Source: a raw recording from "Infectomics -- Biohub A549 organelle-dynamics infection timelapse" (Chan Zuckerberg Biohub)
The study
Live A549 human lung adenocarcinoma cells carrying fluorescent reporters were imaged in 3D over time on Mantis, a correlative label-free and light-sheet fluorescence microscope. With this marker pair, 81 fields were filmed per condition, one well each: uninfected (B2), Dengue virus at MOI 5 (B3) and Zika virus at MOI 5 (B4).

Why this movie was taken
It is one of the Zika fields (well B4), part of a systematic collection for comparing conditions; it was not chosen for what it shows and may be uneventful. Left panel: fluorescence, green = CAAX-mScarlet (plasma membrane), magenta = H2B-IFP (nucleus). Right panel: label-free phase of the same field, one plane. No channel reports which cells are infected. 11 frames, 120 min apart, from 5 h to 25 h after infection (taking the archive's 'hours post perturbation' as the first frame); 0.260 µm per pixel. Fluorescence is a projection that may not span the cells' whole depth, shown with fixed contrast and gamma 0.7; the brightest parts can saturate. Bleaching, drift and focus are not corrected. Fields of one well can overlap, so they are not independent replicates.

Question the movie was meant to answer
What, if anything, changes in the shape, membrane, nuclei, number and position of the cells between 5 and 25 h after Zika virus was added?

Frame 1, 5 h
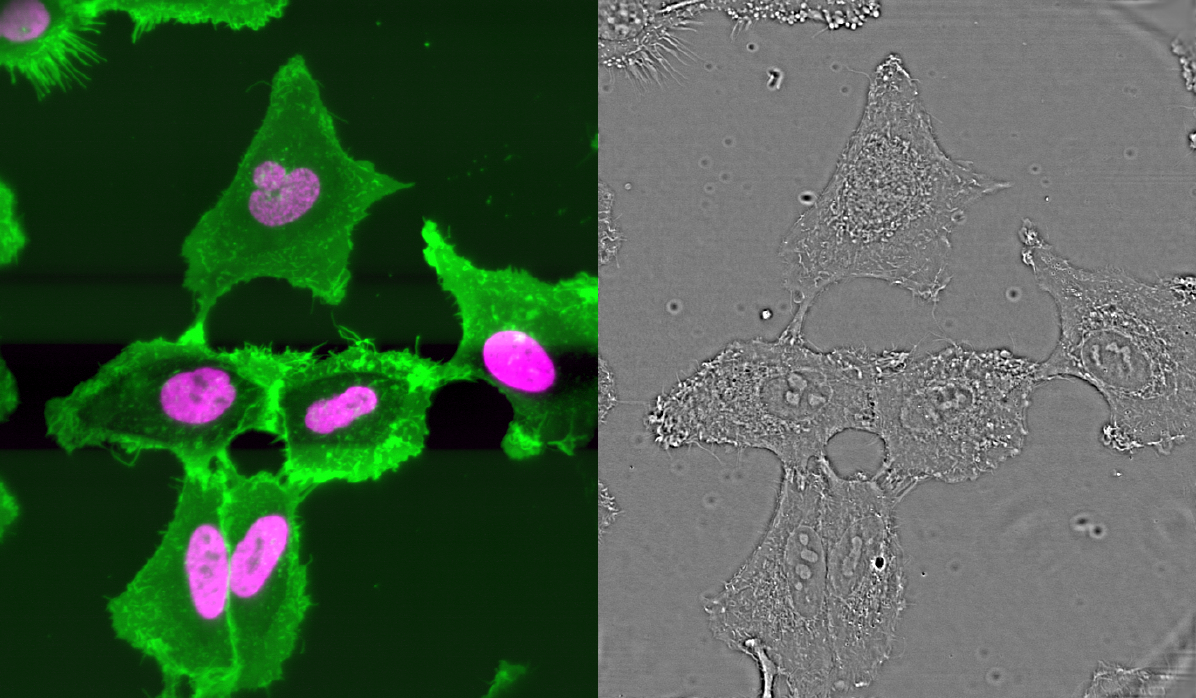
These A549 cells are adherent, epithelial-derived lung cancer cells. CAAX-mScarlet, lipid-anchored mainly in the plasma membrane, outlines their edges, ruffles and contacts, while H2B-IFP marks chromatin. Cortical actin and adhesions normally keep such cells spread, crawling and dividing. In other work, Zika virus enters by endocytosis and replicates on remodelled ER membranes near the nucleus, so early infection can leave the surface and chromatin almost unchanged. Vacuolation, rounding or death, if they come, usually come later. The movie asks whether any such change appears by 25 h, though no marker shows which cells are infected.

At 5 h the cells look viable: six fairly complete cells lie flat in a sparse, loosely connected group, and none has rounded up. Fine membrane protrusions fringe their margins, and thin bridges join neighbours across cell-free gaps. The lower two share a long, straight border with nuclei side by side, perhaps as daughters of a recent division. In most cells nucleoli exclude H2B and stand out in phase, as in interphase. The uppermost cell differs: its nucleus is deeply cleft, its dimmer H2B is more mottled than its neighbours', and no distinct nucleoli show beneath granular cytoplasm. It could be nearing mitosis; nuclear irregularity is also common in A549 cells, so this is not evidence of infection. The dark band across the group is an imaging effect, so membrane brightness there cannot be compared directly.

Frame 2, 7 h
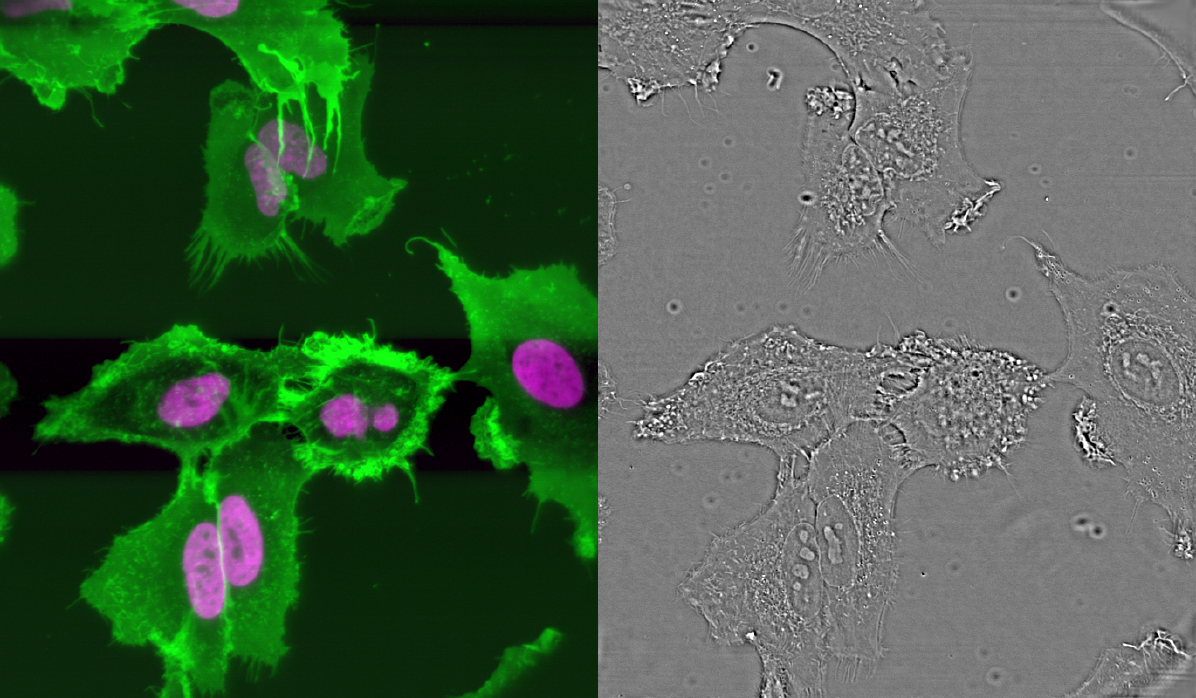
The sheet is remodelling by migration and probably one division. Where the uppermost cell lay at 5 h, two spread cells now abut, each with a nucleus of similarly dim H2B and visible nucleoli. They are probably its daughters, although mitosis fell between frames and a second dim cell crawling in is possible. The pair has lost the bridge to the group below, and a fan of straight fibres on its lower side suggests retraction from former adhesions. A brighter neighbour has advanced from above and drapes finger-like processes over one of them.

The right-hand cell of the central pair has contracted. Its margin is crowded with ruffles, its phase texture is coarser, and strands span the gap opening toward its left neighbour. Its elongated nucleus now appears as two unequal lobes, a sign of deformation or possibly early damage; without strong chromatin condensation, death cannot be called. The lower pair keeps its shared border, so nothing here is a field-wide viral effect.

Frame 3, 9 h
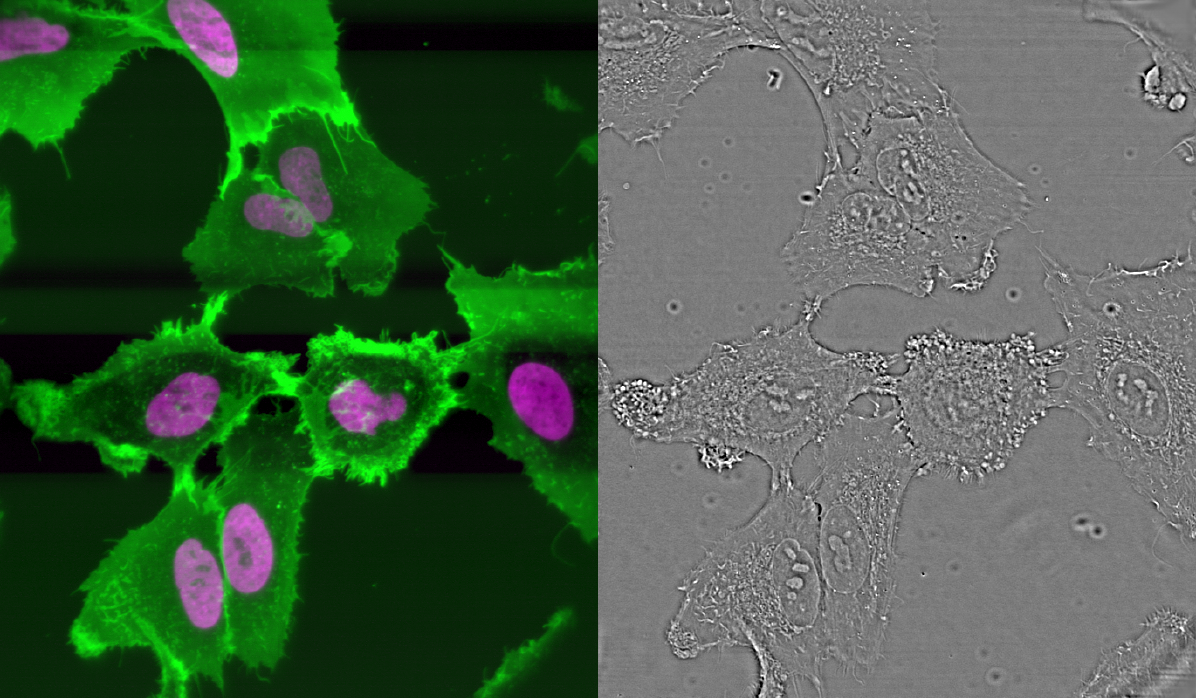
The dim-H2B pair is spreading again, and its lower margin now occupies ground that held only straight fibres at 7 h. In other cells, daughters re-spread along retraction fibres left at mitosis, so this mildly supports the division reading, though ordinary crawling could do the same. The pair's nuclei have turned but stay intact and close together. Above them, the bright neighbour has replaced its long fingers with a broad, scalloped edge over or against the pair, probably a lamella filling in behind exploratory protrusions.

The contracted central cell remains heavily ruffled and coarse in phase, yet it is attached to both neighbours and has not rounded up. Its two H2B lobes are now joined by a clear neck, which favours one lobulated nucleus over the fragmentation of early death. Its left neighbour has also built dense ruffles at its outer end and lower edge, so strong ruffling is no longer confined to one cell. Infection could contribute, but so could normal motility; the lower pair keeps its border and smooth nuclei.

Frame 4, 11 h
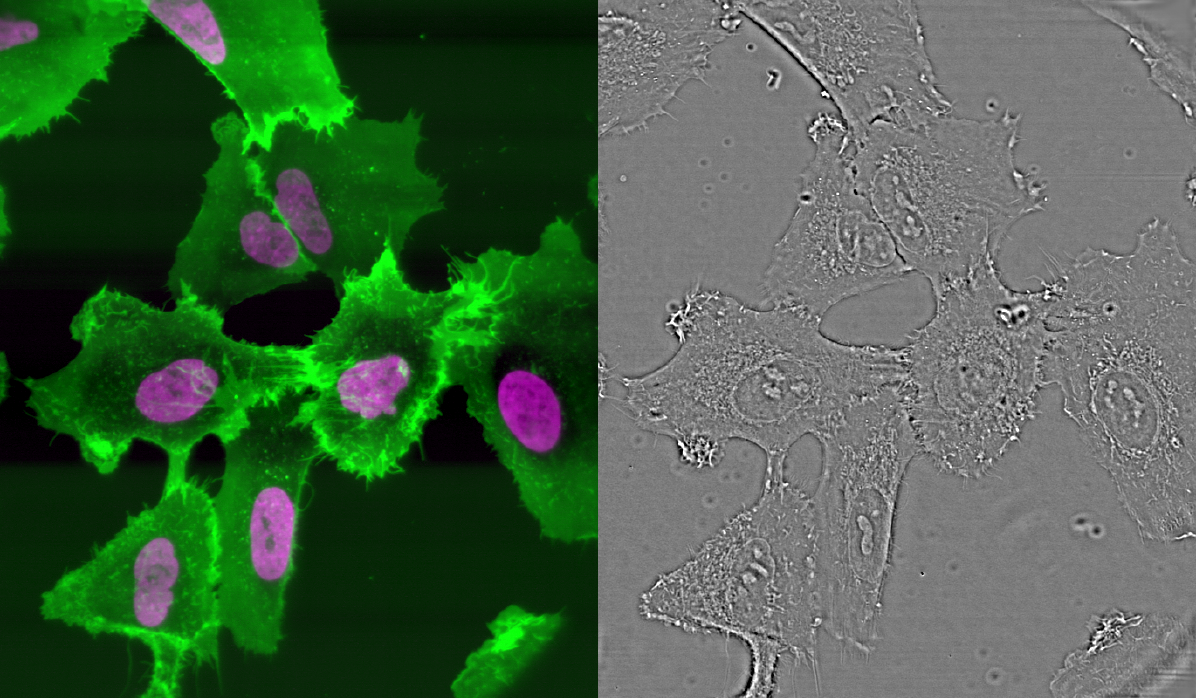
The contracted central cell is recovering rather than dying. It has lengthened and pushed a pointed protrusion up to the dim-H2B pair, its coarse phase texture has smoothed, and its nucleoli are clearer. The two H2B lobes have drawn into one folded nucleus, which weakens the early-damage reading from 7 h. Nuclear shape probably followed cytoskeletal tension as the cell contracted and re-spread. Parallel membrane strands now span a broader contact with its left neighbour, perhaps pulled taut between the two cells.

The dim-H2B pair has formed a straight, membrane-rich seam where the two cells meet, suggesting a maturing or overlapping contact, while the bright neighbour above has drawn back from them.

The lower pair is rearranging without separating: their nuclei have moved from about 15 to 33 µm apart and a gap has opened at the top of their border, but the two cells still touch along most of it. The left cell has become a compact, fringed triangle with a waisted nucleus. Contraction thus appears in one cell as it relaxes in another, which fits ordinary motility; a contribution from infection cannot be tested here.

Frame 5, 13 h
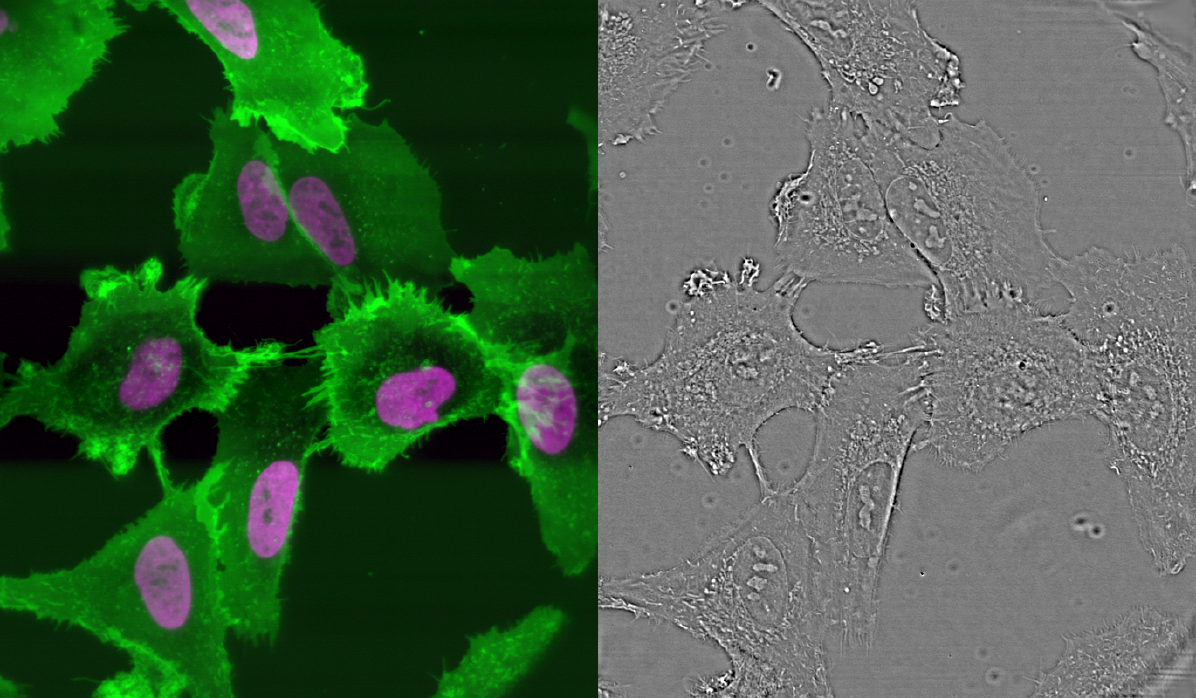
Most of the group is re-spreading, and several nuclei are becoming smoother as it does so. The lower-left cell has gone from a compact triangle to a broad, extended shape, and its waisted nucleus is now a plain oval with clear nucleoli. The right-hand central cell has widened and its folded nucleus has rounded to a bean with one notch. This supports the earlier idea that nuclear shape follows cytoskeletal load, and makes lasting nuclear damage less likely. Membrane folds over the two central nuclei have also thinned, while similar folds now cross the far-right cell's nucleus.

The central cells' broad contact has shrunk to a few taut strands as they pull apart, their nuclei moving from about 51 to 69 µm apart. The lower pair remains in contact with little further nuclear separation. The dim-H2B pair keeps its seam and is advancing a smooth, convex lamella, while the bright neighbour again extends over its top. No cell has rounded up or died.

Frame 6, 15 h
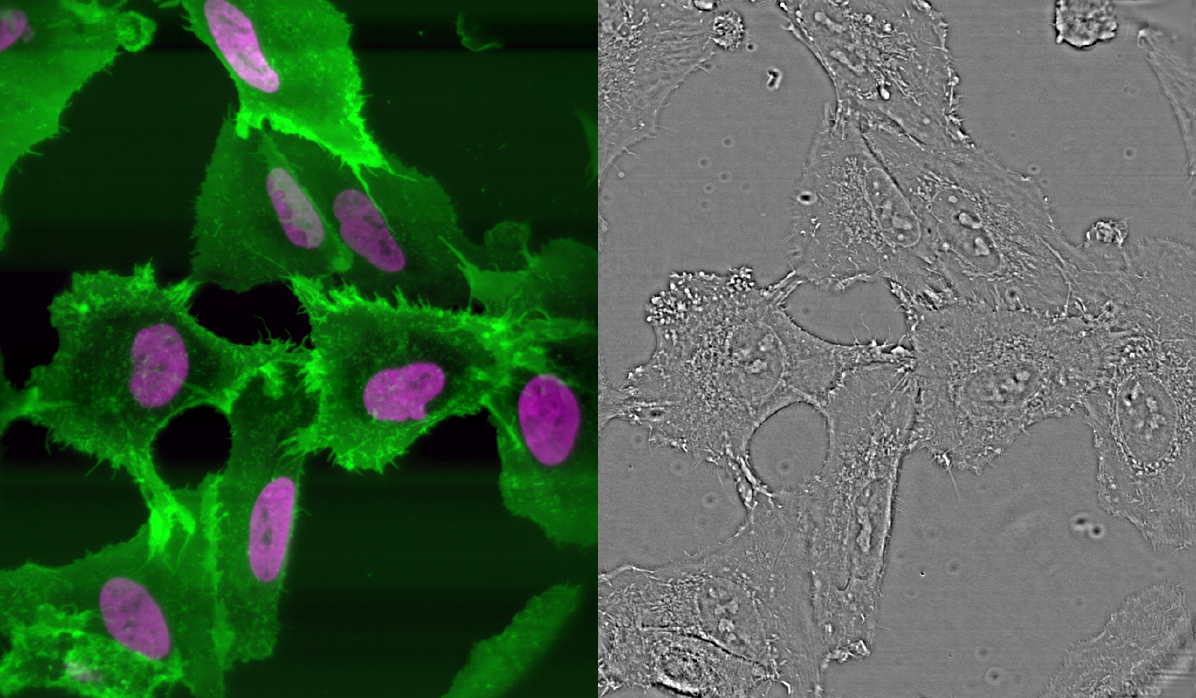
The group is knitting together again. The two central cells' nuclei remain about 64 µm apart, but the contact between them is being rebuilt: the left cell's arm, the top of the tall lower cell and the right cell now meet at a fringed junction that replaces the taut strands. The dim-H2B pair has also spread down onto the right cell's upper edge, and interdigitating protrusions there probably probe and stabilise the contact. Membrane now covers much of the pair's left nucleus, suggesting that one daughter overlaps the other, while their neighbour above again sends pointed processes over them.

A ruffled cell has entered from below and lies over or against the lower-left cell, whose nucleus has shifted away from the tall cell.

Three rounded, granular structures have also appeared. Two are membrane-rich ruffles curling up at the edges of spread cells, one on the cell at the upper left and one above the far-right cell. The third, at the upper right, is a cell-sized body about 16 µm across with only a crescent of membrane signal and no clear H2B. It is probably a rounded cell mostly above the fluorescence depth, perhaps in mitosis; a dead cell or fragment that drifted in is also possible. All tracked cells remain attached with intact nuclei.

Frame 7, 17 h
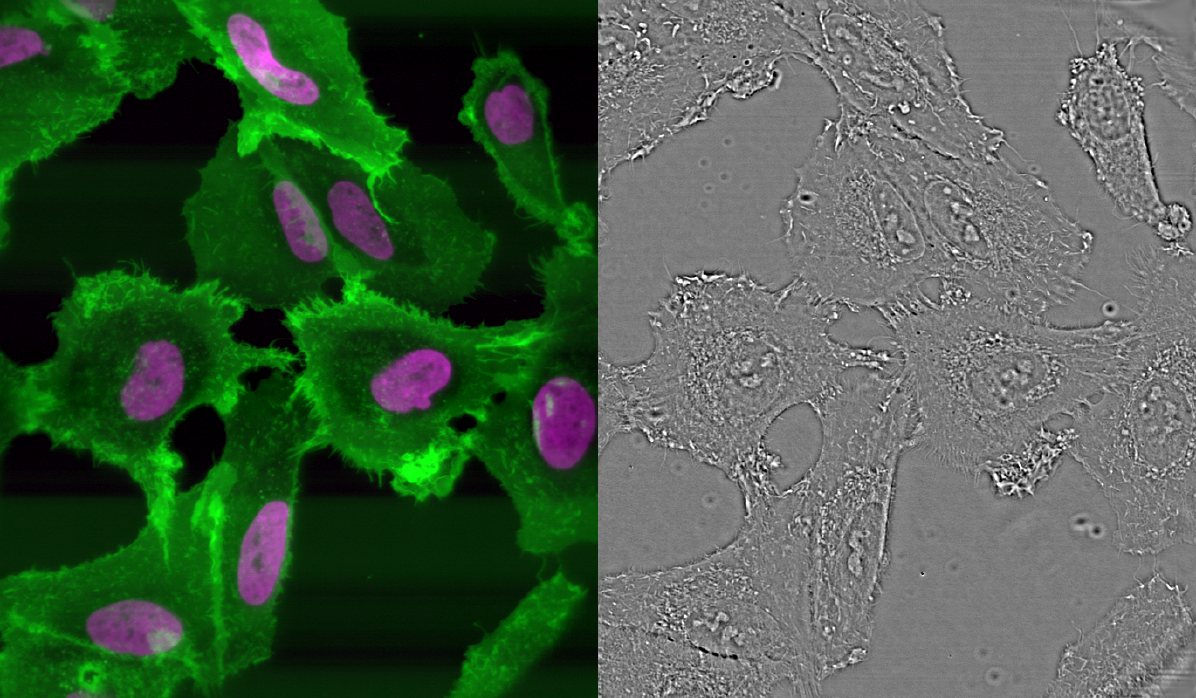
The cells are trading contacts rather than continuing to knit together. The dim-H2B pair keeps its overlapping seam, but its right member has pulled its edge away from the far-right cell. A gap now separates it from much of the right central cell, leaving contact mainly near the seam. Meanwhile the right central cell has built a dense ruffle at its lower edge, where it and the far-right cell have narrowed their gap to small holes, probably by local actin-driven protrusion. The left cell's fringed junction has thinned.

The ruffled visitor has mostly retreated below the lower-left cell, whose nucleus has turned but stays smooth. The bright upper neighbour's nucleus has bent, probably under mechanical load.

At the upper right, an attached, elongated cell with a small, intact nucleus and a beaded, ruffled margin now lies near where the large rounded body was. That body has probably settled and spread, which makes a dead cell less likely, and the small nucleus would suit a daughter re-spreading after division. A separate cell could also have crawled in. No tracked cell shows death or a clear virus-specific change.

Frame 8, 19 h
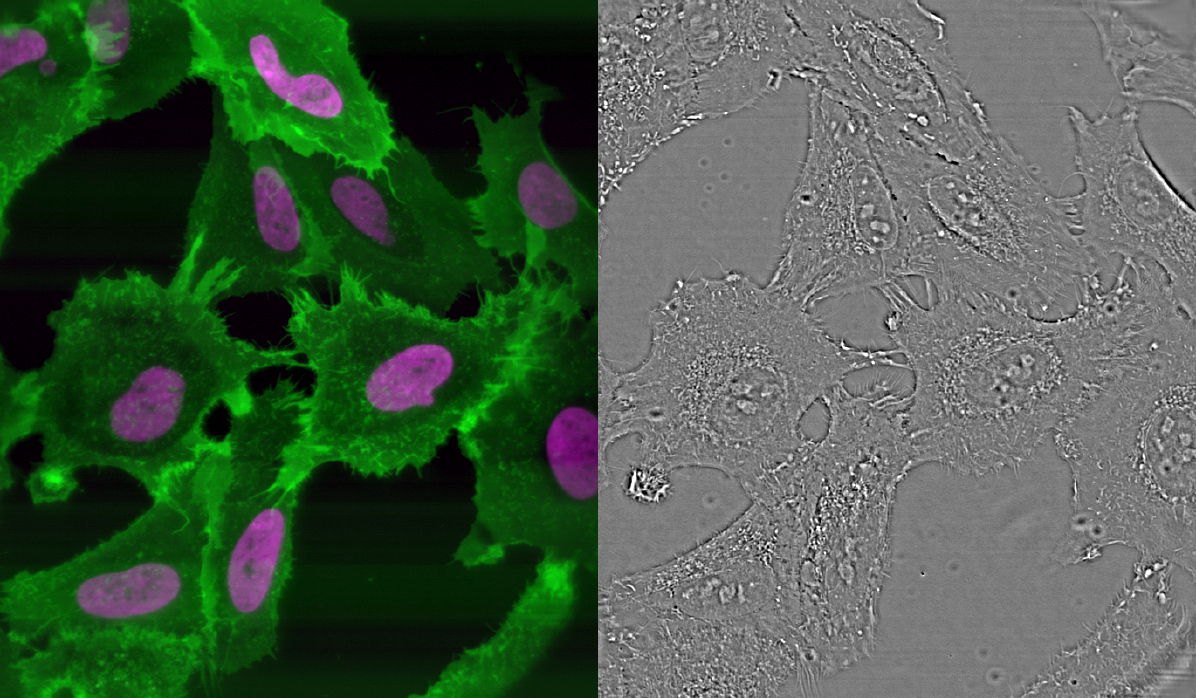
The cells are closing the gaps between them again. The right central cell has lost the dense ruffle on its lower edge, and the holes beside the far-right cell are now a continuous, membrane-rich border, which supports local protrusion filling in a contact. The left cell has shifted toward the tall cell, narrowing the gap between them, and its finger-like processes now reach the dim-H2B pair. The pair's right member meets the upper-right cell, which has broadened and rounded its nucleus, again consistent with spreading relaxing nuclear shape.

The ruffled visitor has advanced again from below. A compact ruffle now sits by the left cell's outer edge, so intense ruffling comes and goes.

The bright upper neighbour's nucleus has pinched further into two joined lobes, probably under load. The tall cell's cytoplasm looks coarser in phase above its nucleus; vesicles, cell overlap or early virus-related vacuolation could explain this, so whether it persists matters. No tracked cell has rounded up or died.

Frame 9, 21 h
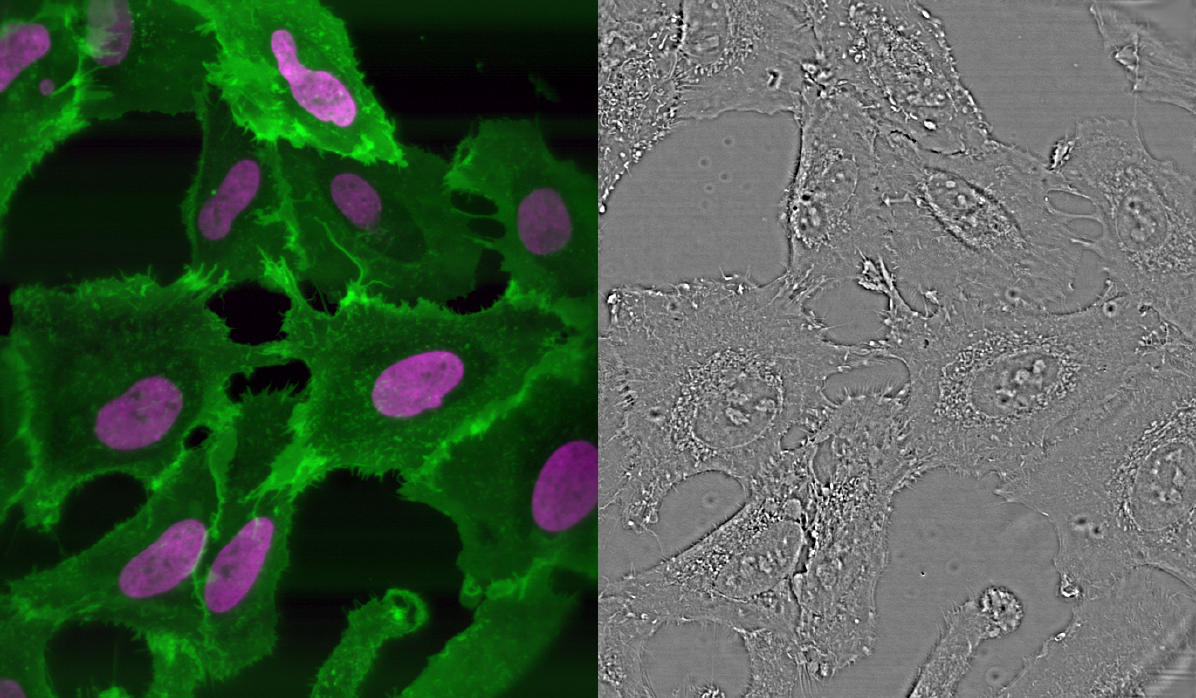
The cells are spreading and flattening, mainly by advancing broad lamellae. The left cell has pushed outward and upward into a wide sheet, and the ruffle at its outer edge is gone. The far-right cell has advanced beneath the right central cell, and their ragged contact is now a long, smoother border, as expected if protrusions mature into a stable junction.

The lower pair has drawn together again: the left nucleus has moved up to the shared border, now a thin membrane line, as the ruffled visitor withdrew from below. Coarse phase texture persists in the tall cell but lies mostly along that border, so overlap or vesicles explain it at least as well as viral vacuolation.

In the dim-H2B pair, the left nucleus has swung to the outer edge and become waisted. The right one's H2B looks shorter, but phase shows a longer nucleus, so limited imaging depth is likelier than shrinkage. Gaps have reopened beside the upper-right cell. A process entering from below ends in a ring-shaped ruffle, perhaps a macropinocytic cup or a retracting tip. No tracked cell is dying.

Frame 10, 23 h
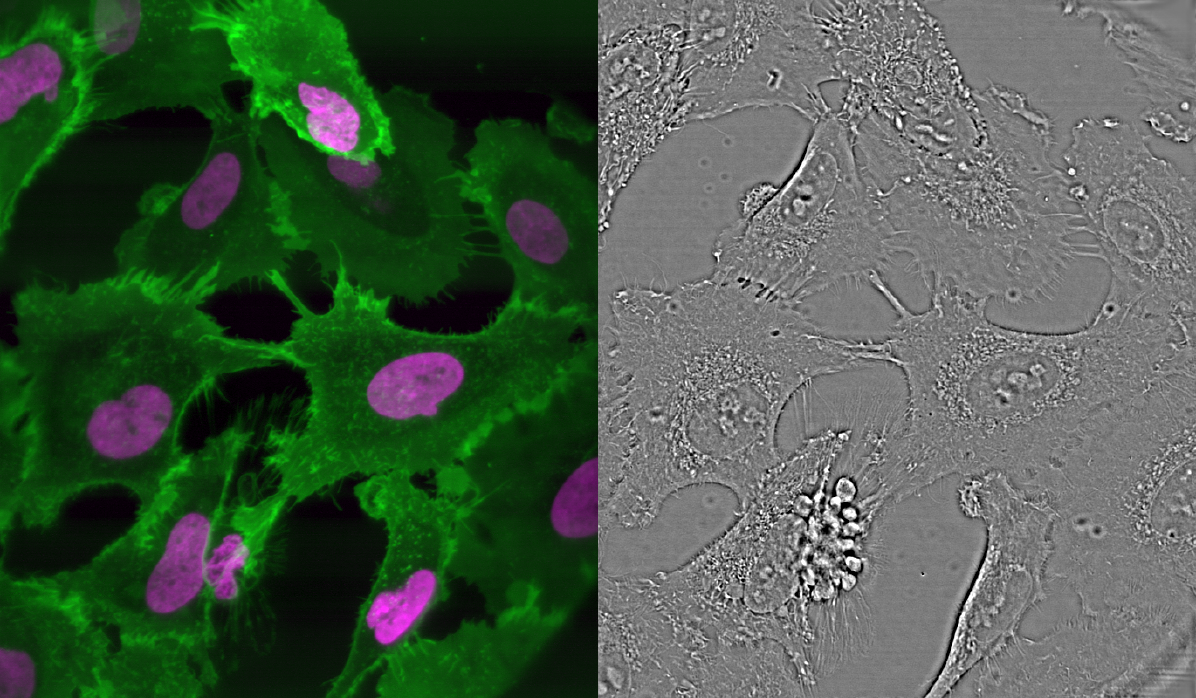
The tall cell of the lower pair has collapsed, probably by apoptosis, the first likely death among the tracked cells. Its spread body has shrunk into a cluster of round, refractile blebs, leaving a halo of retraction fibres where it was attached, and its smooth nucleus has become small and crumpled. Blebbing of this kind usually reflects actomyosin squeezing a cortex that is losing its hold on the membrane. Mitotic rounding also leaves retraction fibres, but the blebs and irregular H2B without a chromosome plate argue against it. The coarse texture at 19–21 h may have been an early sign of stress, though its cause remains unclear. Zika could be responsible, but uninfected cells also die occasionally.

Its partner remains spread and intact. The cell from below has advanced to the central cells with its ring-shaped ruffle still at the front, so this was a leading-edge ruffle, not a retracting tip. The bright upper neighbour's two-lobed nucleus has become compact and now overlaps the dim-H2B pair's right nucleus.

